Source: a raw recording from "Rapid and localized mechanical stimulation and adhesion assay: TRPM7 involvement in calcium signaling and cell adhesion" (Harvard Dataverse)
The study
The authors vibrate the gel beside cultured human umbilical vein endothelial cells (HUVECs) with a glass probe and record calcium. One series varies gel coating to vary adhesion; another compares TRPM7 siRNA with non-targeting siRNA.

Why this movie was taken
It is one of many single-field recordings in the coating series, collected to compare calcium signals between coatings. The label FN is read as Low Fn: 20 kPa polyacrylamide with 5% of the normal fibronectin, no crosslinker and no siRNA; 37 °C. Left: DIC. Right: same field, YPet/ECFP ratio of the Cameleon calcium sensor (higher = more calcium), log colour scale: blue ≤1.5, cyan 2.0, green 2.7, yellow 3.7, red ≥5. Brightness follows sensor fluorescence; colour in dim areas is unreliable. 40x widefield; pixel size not recorded (about 0.4 µm, inferred). 20 unevenly spaced frames at 0, 30, 60, 90, 120, 291, 296, 306, 316, 326, 336, 346, 356, 366, 376, 406, 436, 466, 496 and 526 s. One stimulus was logged between frames 5 and 6 (120-291 s), while imaging was paused; its exact time and the probe position are not logged. Per the paper, the probe was set 6 µm from the cell edge, vibrated briefly at about 207 Hz and lifted, and imaging then resumed. Fluorescence was smoothed and background-subtracted per frame; no bleach or drift correction.

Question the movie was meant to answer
Does the calcium ratio differ before and after the vibration in a cell on this coating, and if so where and for how long?

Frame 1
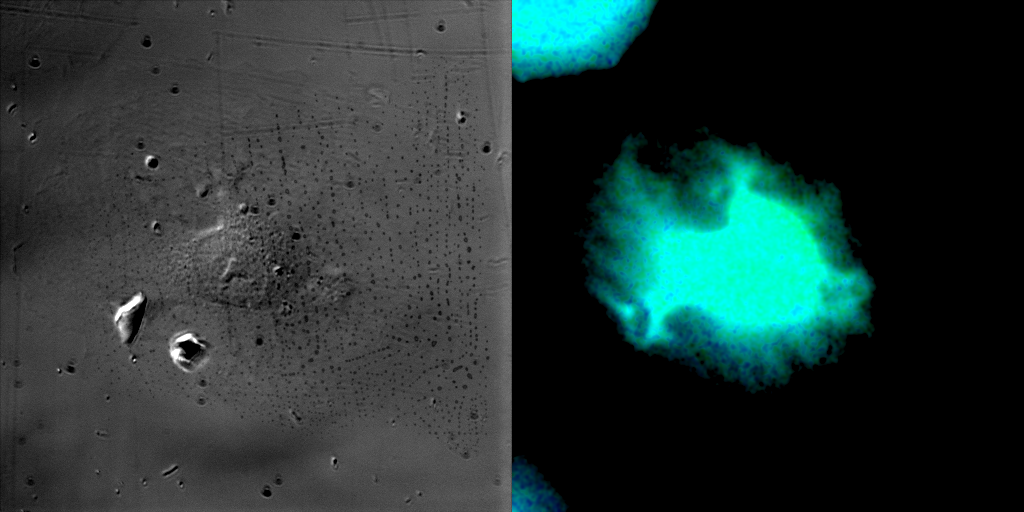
The system is a single human endothelial cell gripping a soft gel through integrins, which bind fibronectin and link it to the actin cytoskeleton. Such cells normally keep cytosolic calcium near 100 nM by pumping it out across the plasma membrane and into the ER. Stretch can raise it through mechanically gated channels, with TRPM7 the candidate in this study, and ER release can amplify that entry. Cameleon reports the balance: calcium-bound calmodulin folds the sensor, bringing ECFP and YPet together and raising the ratio. The experiment will shake the gel and ask whether that pull, passed through adhesions on sparse fibronectin, opens a calcium path.

Now, before any logged stimulus, the cell appears to be at rest. The ratio is low and nearly even across its body, slightly above 2, with no hot spot or wave front, although one frame cannot exclude slow oscillation. Despite the reduced ligand, the cell has spread: a thick, granular body, drawn into points with concave margins between them, sits within a broad, thin lamella. The lamella is dim probably because it holds little sensor, so its apparent calcium is unreliable. Parts of two neighbours also show low ratios, offering a limited comparison.

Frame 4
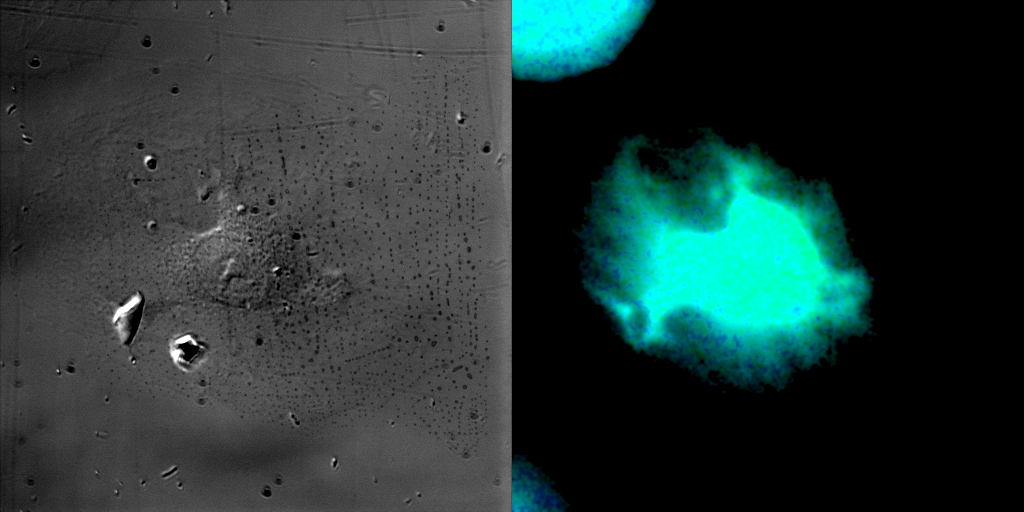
The cell is still holding resting calcium, with pumping balancing leak across the plasma membrane and ER. Through four samples (this fourth frame is 90 s on the recording schedule, before the stimulus), the ratio in the thick body stays near 2.1, varying by less than 1%, and its faint speckle flickers without growing or travelling. That argues against a slow, large oscillation of the kind agonists such as histamine can drive in endothelial cells, though a transient lasting a few seconds could fall between samples 30 s apart. The better-sampled neighbour is also steady.

The body keeps its points and concave margins, so the adhesions and cytoskeleton probably carry a steady tension even on sparse fibronectin. Ordinary traction is therefore not producing a detectable calcium rise here. Most of the lamella's faint edge holds its place, but at one corner the flank appears to draw in by about 2 µm (pixel size inferred), a slow withdrawal already under way before any stimulus. This gives a stable calcium baseline for judging the vibration.

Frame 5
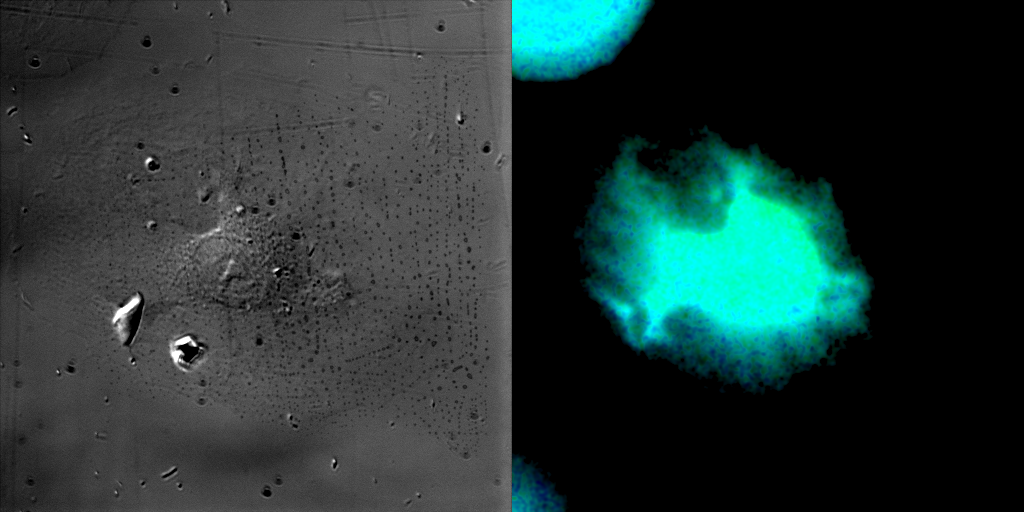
The cell is still at resting calcium in this fifth and last sample before the vibration (120 s on the recording schedule). The ratio across the thick body is unchanged, near 2.1. Only one rounded margin reads higher, by 1 to 2%, and that is about as small as the frame-to-frame flicker there. It forms no focus or advancing front, so sensor noise or a slight focus shift would explain it as well as channel opening would. The better-sampled neighbour stays low too.

The body's points and concave margins are unchanged, giving no sign of detachment or contraction. Granules in part of the body stand out more sharply in DIC, probably from a small focus change rather than reorganisation.

The resting reference therefore covers two minutes. Its body average varies by well under 1%, so the stretch-triggered rise seen in most HUVECs vibrated on well-coated gels (PMC3203865), spreading through the cell or staying near the probe, should stand out clearly against it.

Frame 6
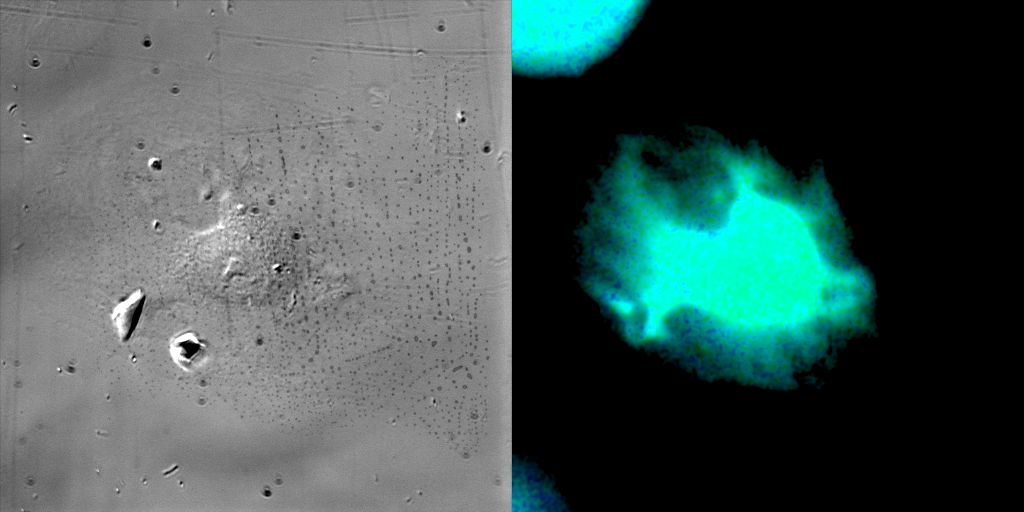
The cell is at resting calcium in this first sample after the vibration (291 s on the recording schedule). The thick body averages about 1% above its earlier level, the highest so far, but the neighbour rises almost as much. One side of the cell reads slightly higher and the other lower, with no hot spot at any margin. DIC lighting also changed across the pause, so an optical cause is likelier than calcium entry. The marginally higher rim of the last sample has not persisted.

The published protocol resumed imaging immediately after the vibration (PMC3203865). In three other cells of this dataset that responded, two of them on this coating, the ratio was locally 60 to 90% higher in the first sample and faded over about 20 to 40 s or longer. If imaging resumed as promptly here, the pull probably opened too few channels to measure, perhaps because sparse fibronectin passes little force. But the exact stimulus time is not logged and this pause is longer than theirs, so a brief rise cleared by the pumps remains possible.

The body keeps its points and concave margins, so the cell stayed attached without gross contraction. The lamella was not still: at the corner whose flank was drawing in, a tapered projection now reaches about 4 µm beyond the old edge (pixel size inferred), a local remodelling that could have occurred without the stimulus.

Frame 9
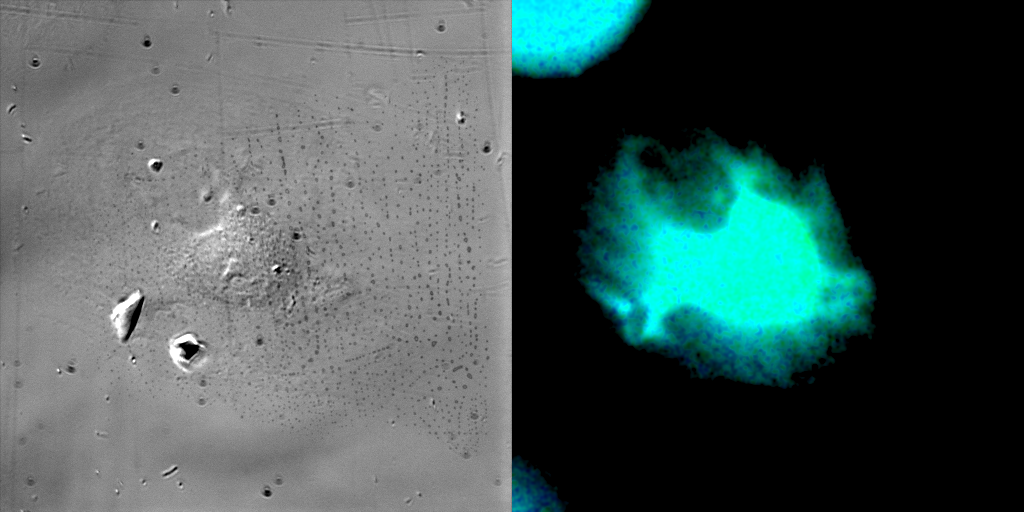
The cell stays at resting calcium through the first densely sampled stretch after the vibration (291 to 316 s on the recording schedule), with pumps apparently matching leak. At 5 to 10 s spacing, a transient lasting tens of seconds should show, but the ratio in the thick body stays near 2.1, with no focus at a margin and no travelling front. It does ease by about 1.5%, most of it within the first 5 s, and ends close to its level before the vibration. The neighbour eases by a similar amount over the same samples, so this is more likely a shared sensor or optical effect than the last trace of a rise being cleared from this cell. Fluorescence in the lamella dims too, as expected if frequent exposure bleaches the sensor.

This argues against repeated calcium spikes or a delayed ER-driven wave beginning in this window. In other cells of this dataset that responded, a local rise was still clear 10 s after imaging resumed, so its absence here favours little or no response, unless imaging resumed late. The body's points and concave margins hold, and the corner projection remains, so the cell shows no sign of the contraction or loss of adhesion that a strong calcium response might have driven.

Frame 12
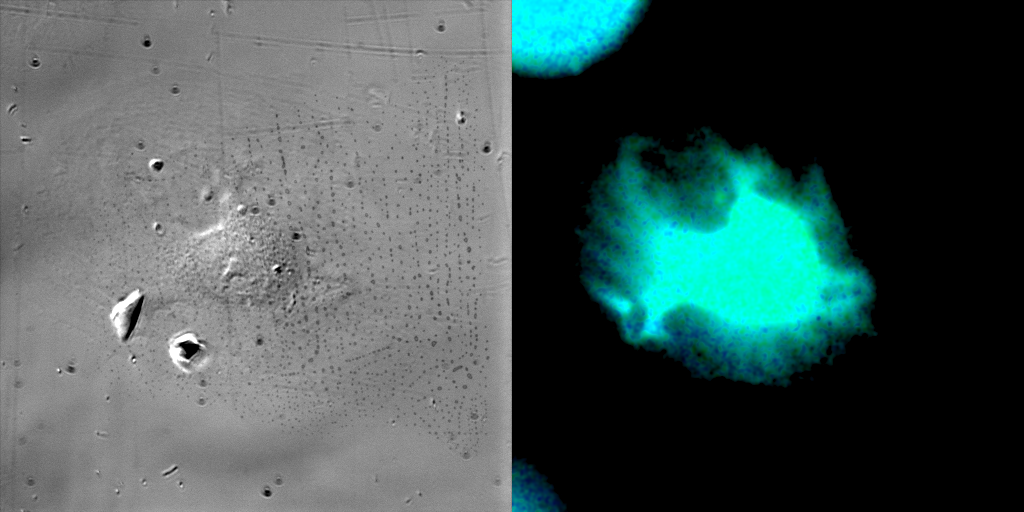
The cell remains at resting calcium from 316 to 346 s on the recording schedule, with leak and pumping still apparently in balance. Sampled every 10 s, the ratio in the thick body stays slightly above 2, and its speckle reshuffles without building into a focus or a front. The slight easing suggested in the last note does not clearly continue. That gives little support to a slow tail of clearance, though a rise fully cleared during the pause would look the same.

The small difference across the body, with its rounded part reading slightly higher than its narrower part, persists, so it is probably a standing feature of the cell or of the ratio measurement rather than a response. No delayed ER release or renewed entry is detectable. The body also keeps its points and concave margins, so attachment and tension appear to be holding, and the better-sampled neighbour stays low.

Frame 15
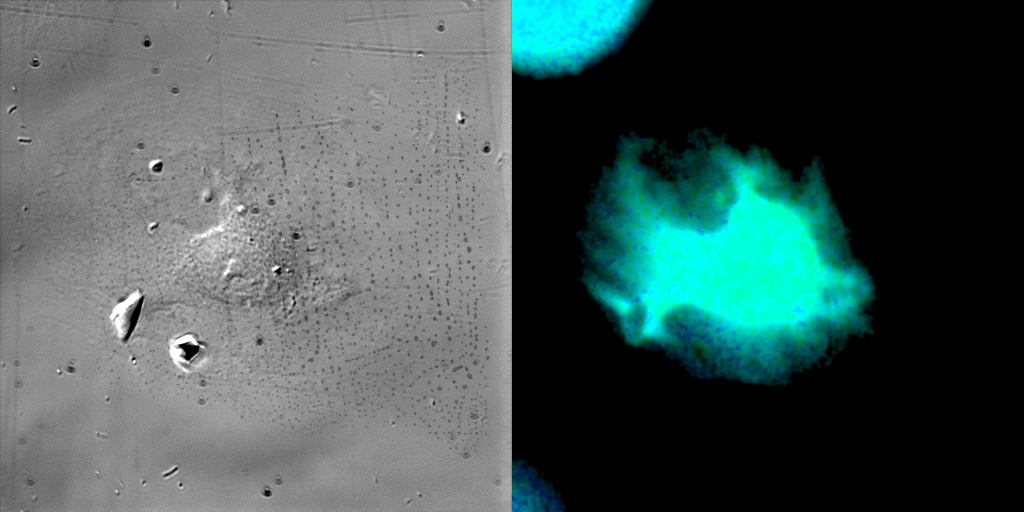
The cell is still holding resting calcium from 346 to 376 s on the recording schedule, now 85 s after imaging resumed. The ratio in the thick body stays near 2.1, and the rounded part still reads marginally higher than the narrower part. Small low-ratio specks appear along one concave margin at 356 s and again, fainter, at 376 s. Another, near the opposite margin, is visible at both 366 and 376 s, at a spot where one was already present before the vibration. They do not spread, so they are probably standing features or measurement effects where the cell thins, rather than calcium responses.

The continued flatness adds a little about the ER. In endothelial cells, emptying the ER, as agonists such as thrombin do, opens store-operated entry (PMC5316956), which can hold calcium raised. No such plateau is visible here, so a large, lasting store depletion is less likely, although a brief entry through stretch-gated channels, quickly pumped out, remains possible. The body keeps its outline and the lamella its small corner projection, with no sign of delayed contraction or detachment.

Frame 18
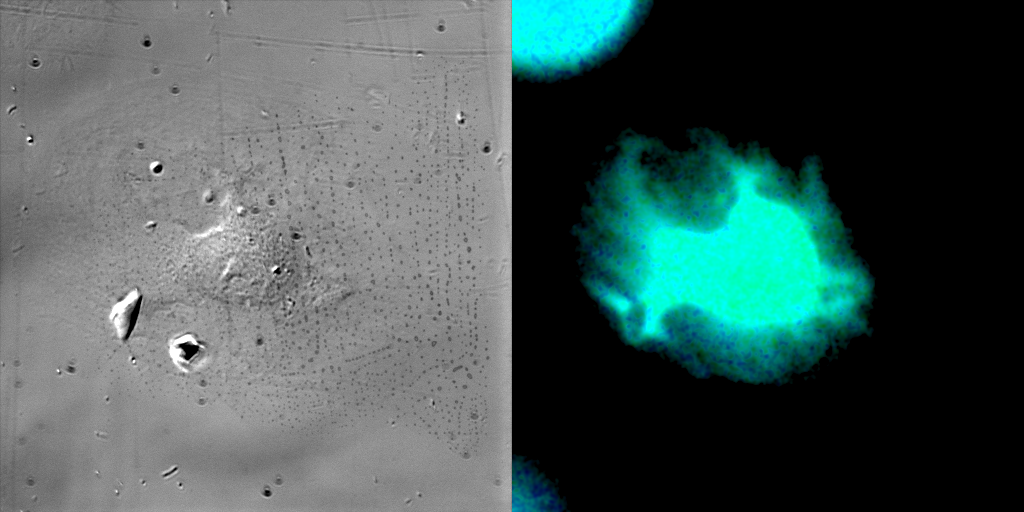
The cell continues to hold resting calcium from 376 to 466 s on the recording schedule, 175 s after imaging resumed. The ratio in the thick body stays near 2.1. Its rounded margin reads marginally higher once, at 406 s, then settles back, much as it did before the vibration, so this is no evidence of a delayed response.

The low-ratio speck near the opposite margin is larger at 406 s and gone by 436 s. Free calcium mixes within seconds over such distances, and the speck has come and gone at this same spot since before the vibration, so a real calcium dip is unlikely. An organelle that excludes sensor, or moves between the two sensor exposures, is a likelier cause.

The lamella keeps remodelling while calcium stays flat: the corner projection becomes longer and narrower as its flank draws back slightly. Since that withdrawal began before the vibration, this is probably ordinary edge turnover around a persisting adhesion.

The 30 s spacing could again miss a brief spike, but not a sustained plateau. The body's points and concave margins persist, so attachment still appears stable.

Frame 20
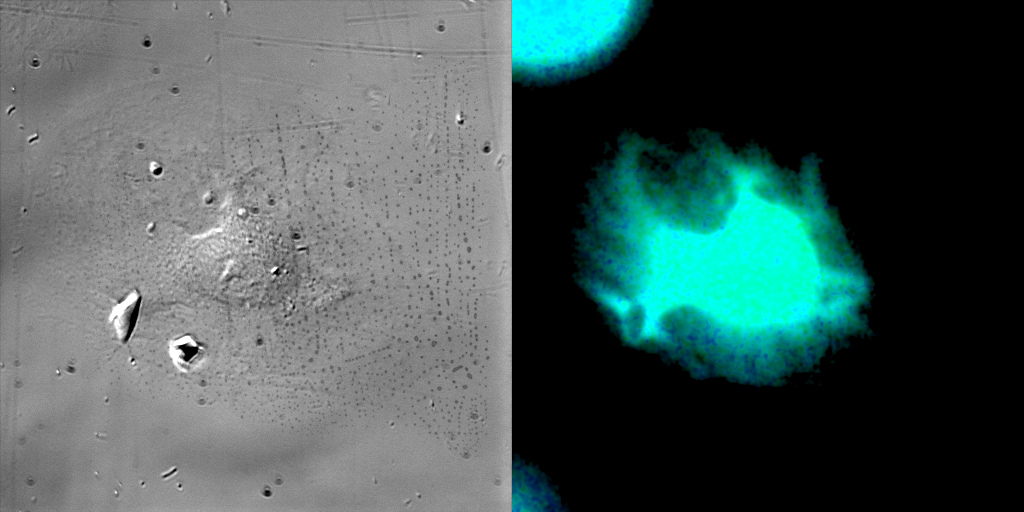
The cell ends the recording at resting calcium, from 466 to 526 s on the recording schedule and 235 s after imaging resumed. The ratio in the thick body edges up by less than 1% at 496 s, then falls back by 526 s to its starting level. That shift slightly exceeds the scatter of the body average before the vibration, but the neighbour rises and falls with it, and low specks return along the concave margin in the same frame, so a small optical or focus change explains it better than channel opening or ER release.

The movie therefore shows no lasting calcium difference after the vibration and no local site of response. Sparse fibronectin may have passed too little force to open channels, or pumps may have cleared a brief rise before imaging resumed. The first is favoured if imaging resumed at once, as the protocol states, but this cell cannot prove it, nor test TRPM7.

The body's points and concave margins persist to the end, so whatever pull it felt left no visible detachment or sustained contraction. At the remodelling corner the projection now stands roughly 9 µm beyond the edge seen before the vibration (pixel size inferred), beside a flank that has drawn back. Judging the effect of the coating needs more cells on each coating and imaging through the stimulus.

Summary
An endothelial cell keeps cytosolic calcium low by pumping it out or into the ER. Stretch, passed through integrins and actin, can open channels; ER release can amplify the entry (PMC3203865). Cameleon reports the balance as a YPet/ECFP ratio.

On the recording schedule, the cell rested from 0 to 120 s with a nearly even ratio near 2.11 in its thick body. The vibration fell in the unimaged gap between 120 and 291 s. From 291 to 376 s, mostly sampled every 10 s, no focus, front or repeated spike appeared, and none followed in the sparser samples to 526 s. The body's average ratio was the same before and after (both about 2.11). It read about 1% high at 291 and 496 s, when the neighbour also rose, so these are probably optical. The body kept its points and concave margins throughout, while one corner of the lamella remodelled slowly. The cell therefore stayed attached, without gross contraction.

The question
The movie answers this partly. No convincing calcium rise after the vibration, local or cell-wide, appears in any sample from 291 to 526 s. Compare 0 and 120 s with 291, 316, 376 and 526 s (labelled 0, 111, 138, 221, 388 and 526 s): the body stays within about 1% of its resting ratio. Three other cells of the dataset, two on low and one on full fibronectin, show what a response looks like: a local rise of 60 to 90% in the first sample after the pause, fading over about 20 to 40 s or longer. Nothing like it is present here.

Under the published protocol, imaging resumes immediately after the vibration (PMC3203865), so this cell most likely did not respond measurably. That is not certain: the stimulus time is not logged, the pause was 171 s against 80 to 100 s in those cells, and a rise cleared before 291 s would be missed. This cell also cannot show that sparse fibronectin prevented a response, because two of the three other low-fibronectin cells examined did respond.

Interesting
1. The lamella remodels while calcium stays low. At one corner the flank draws in from the start, before the vibration. By 291 s a narrow projection has appeared there, and by 526 s its tip lies roughly 9 µm beyond the old edge (pixel size inferred). Because the tip moves outward, this is not only a fibre left behind by retraction; extension near a persisting adhesion is a better guess. Confidence is moderate in the shape change, low in its cause, as the edge is faint. A membrane marker with labelled paxillin, in vibrated and unvibrated cells, would test this.

2. The body's rounded part reads about 1.5 to 2% higher than its narrower part before and after the vibration. This could reflect a nuclear contribution, cell thickness or a real calcium difference. Confidence that it persists is high; that it is calcium, low. A nuclear dye, a calcium-insensitive Cameleon and in-cell calibration would separate these.

3. The sensor dims reversibly with sampling rate. Lamella fluorescence falls about 5% from 291 to 376 s and partly recovers when 30 s spacing returns. The neighbour's ratio averages about 1% lower during dense sampling, with no such overall fall in this cell's body. Partly reversible bleaching is a likely cause; YFP acceptors are prone to bleaching (PMC5607329). Confidence is moderate in the dimming, low in its cause. Unstimulated fields with varied exposure would test it.

